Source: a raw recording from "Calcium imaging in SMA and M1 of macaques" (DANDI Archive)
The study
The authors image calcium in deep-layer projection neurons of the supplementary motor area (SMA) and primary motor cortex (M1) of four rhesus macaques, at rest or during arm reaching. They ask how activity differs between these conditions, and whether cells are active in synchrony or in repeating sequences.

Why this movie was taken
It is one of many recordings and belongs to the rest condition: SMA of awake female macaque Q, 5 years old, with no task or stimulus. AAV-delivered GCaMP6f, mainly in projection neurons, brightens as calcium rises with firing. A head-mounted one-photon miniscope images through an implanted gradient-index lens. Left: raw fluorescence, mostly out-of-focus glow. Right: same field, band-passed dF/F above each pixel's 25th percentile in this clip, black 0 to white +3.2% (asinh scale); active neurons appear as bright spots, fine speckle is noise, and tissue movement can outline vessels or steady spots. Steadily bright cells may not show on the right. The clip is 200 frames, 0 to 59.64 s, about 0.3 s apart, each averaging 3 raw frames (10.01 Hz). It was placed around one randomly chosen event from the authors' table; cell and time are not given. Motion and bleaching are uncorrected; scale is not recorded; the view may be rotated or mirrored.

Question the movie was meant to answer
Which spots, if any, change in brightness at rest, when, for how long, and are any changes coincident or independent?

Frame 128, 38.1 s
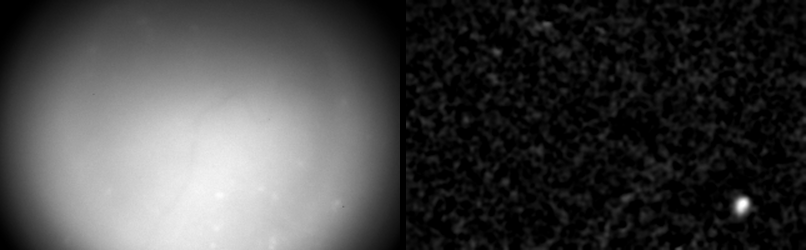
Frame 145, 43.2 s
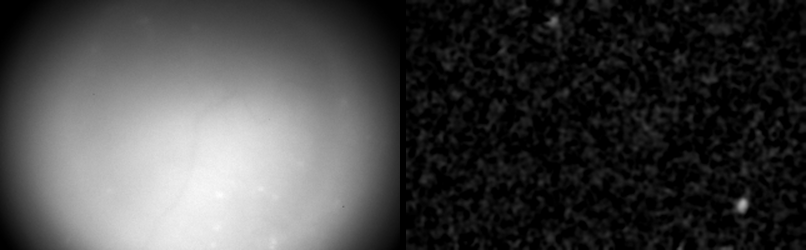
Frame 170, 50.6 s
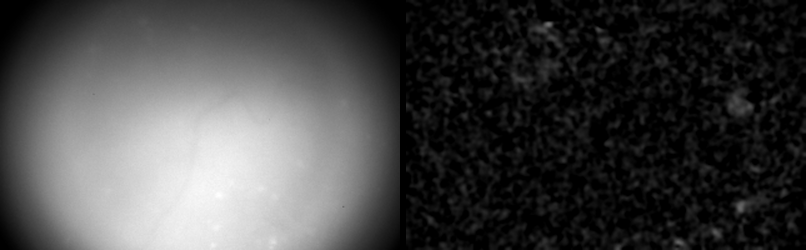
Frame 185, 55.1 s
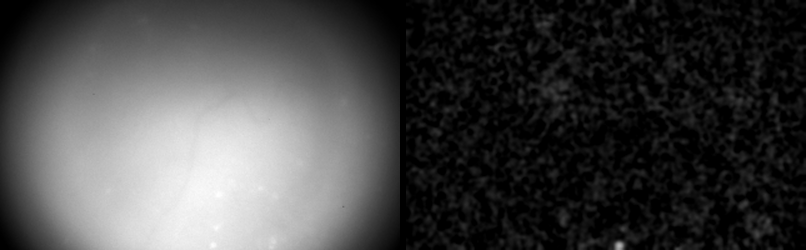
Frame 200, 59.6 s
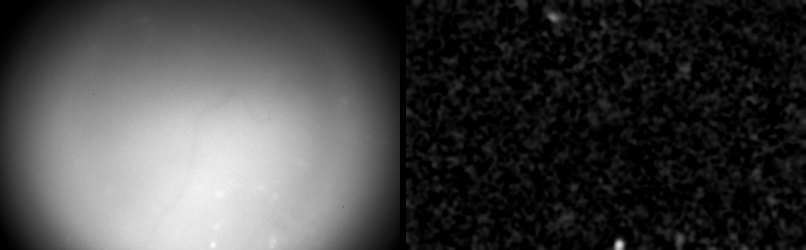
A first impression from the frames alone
A branching, process-shaped signal lights up for about a second next to an already active cell. At 55.7 to 56.9 s a line with a side arm brightens. The arm reaches toward the tonically active cluster cell, and a bright streak also shows in raw fluorescence at 56.0 s. The shape is absent at 55.1 s and 57.8 s, while the cell stays bright. It does not trace the dark vessel and is much longer than a soma. It may be calcium in dendrites of the active cell (a dendritic event or backpropagating burst), in a passing bundle of processes, or in non-neuronal processes along a vessel. A small vessel narrowing and absorbing less light would also brighten a line, and the whole-field glow rises at the same time.

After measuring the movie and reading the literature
A nerve-cell branch briefly lights up
In a resting monkey's movement-planning cortex, a thin line beside an active nerve cell brightened once for a second or two, most likely calcium in a branch of a different nerve cell whose body lies outside the picture, because the neighbouring active cell showed no matching change.

What cannot be tested comes first. There is no calcium-independent channel, no 10 Hz data and no access to the rest of the recording, and this is one event in one 60 s clip. The first reader's link to the active cell is not supported by that cell's own signal.

What is seen: a thin line at the lower field edge brightens once, peaking at 56.0 s at 0.76%, about 12 times its noise, rising in about a second and fading with a 1.45 s constant. Of 287,028 placements of the same shape across the clip, only two match its strength: itself and a broader patch at frame 76; no inverted placement does.

Before it fires, the line is already present as a faint bright streak, exactly on the same pixels. That is what an indicator-filled process should look like, and the opposite of a blood vessel. In nine of nine vessel segments measured in three movies of this monkey, brightness wanders up and down but never exceeds 0.37%. Vessel brightening is therefore real but about half as strong; a hidden small vessel remains possible. Registration changes nothing, and larger glow swings give no line, although this event does coincide with one glow peak.

The active cell 35 pixels away climbs slowly and has no transient when the line does, in either panel. Against my reading, a side arm towards it beats all 1,077 control placements at three frames, but not at two others in the same second, and then dips negative. It may be a branch or a crossing process. In mouse visual cortex, dendritic events without a somatic one were rare. I infer a process of another neuron with its body out of view, about 70%; a local dendritic event in the visible cell, about 12%.

One positive control exists: in rec_16120158 a soma at the edge and a process over 120 pixels long peak together. A second line there, without a visible soma, partly meets a vessel and is not clean. So long lines appear in one of five other movies, and short processes on active cells in two.

Could processing have made it? The line is in the raw panel without the band-pass display, so the projection did not create it; three-frame averaging and the border can blur onset and cut length, and my own local filter can produce negative halos near the brightening cell, a possible cause of the arm's dip.

The source paper discards 'dendritic segments'. The nearest opened paper, PMC8211867, imaged single processes in superficial macaque motor cortex with two photons. What is left is a single deep-SMA, one-photon example: ordinary biology, modest interest.

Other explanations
(1) Local dendritic event in the visible cell, about 12%. For: side arm beats 1,077 of 1,077 controls in 3 of 5 frames 185-189. Against: no somatic transient (0 of 1 event); the arm is irregular; the line itself passes over 30 px from the cell. A backpropagating burst in that cell is worse still, since it needs a somatic transient. In mouse V1 layer 5 only 1.4% of tuft events lacked a somatic one (PMC6974354).
(2) Vessel narrowing or movement, about 8%. For: in rec_16120158 the upper part of the second line meets the large vessel, and in rec_16120159 a faint vessel-following brightening reaches 0.37% at frame 199. Against: standing bright, not dark, line; in 9 of 9 vessel segments traced in three monkey Q movies the maximum is 0.23-0.37%, about half the line's 0.76%, with dips of similar size below the median; in the main movie, vessel thirds stay within -0.28 to +0.26% during frames 183-195. A hidden small vessel is not excluded.
(3) Glial or perivascular cell process, about 6%: indicator mainly in projection neurons and a roughly 1 s rise argue against (inference), untested.
(4) Motion, focus or glow artefact, about 4%.
(5) Crossing of two separate processes giving a false branch: compatible with the best explanation, and not separable here.

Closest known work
Nearest: PMC8211867 (opened, keyword passages): two-photon calcium signals in single dendrites/axons of macaque motor cortex, GCaMP6f, with signals traced to layer 5 cells. Same: macaque, motor cortex, process-level calcium. Differs: two-photon, superficial layers, reaching. Left as new: only one example in deep SMA at rest by one-photon imaging.
PMC12192352 (opened, passages and Methods): source; discards dendritic segments.
PMC6974354 (opened, keyword passages): mouse V1 layer 5, tuft events almost always coupled to soma.
PMC8329299 (opened, keyword passages): commentary on PMC8211867 and on one-photon deep PMd imaging by Bollimunta et al., which I did not open.
PMC9588025 (opened, keyword passages): GRIN two-photon of deep neurons in an anaesthetised monkey; somatic calcium.
PMC8382832 (opened, keyword passages): one-photon macaque V1; no dendritic event in the passages found.
PMC12119086 (not opened; abstract opening in search): blood-related occlusion as a confound.

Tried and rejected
Motion, glow coupling and travelling onset tested and not supported. An oriented-line detector over all movies was dominated by somata and its sign-flipped maxima were as large as the event's response (0.63 against 1.00 in the main movie), so it could not count recurrences; the later shape-matched scan replaced it, and applies to the main movie only. First hand-drawn line in rec_16120158 missed the process (-0.05%); a ridge trace replaced it, chosen after seeing the event frames. The second line there also brightened around frames 51-54 (0.6%) with a noisier baseline (SD 0.129), so it may mix process and vessel signals and is not a clean control. The cell's unsaturated raw pixels gave +1.84% without local subtraction; not used because whole-field glow rises then. Line mask was drawn after seeing the event, so its z is post hoc; the 287,028-placement scan is the guard.
Corrections to my first report: side-arm controls now number 1,077 and avoid line and cell; the highest line frames are ten, not nine; the kinetics alone do not identify a dendrite, because the partly vessel-aligned line decays similarly.

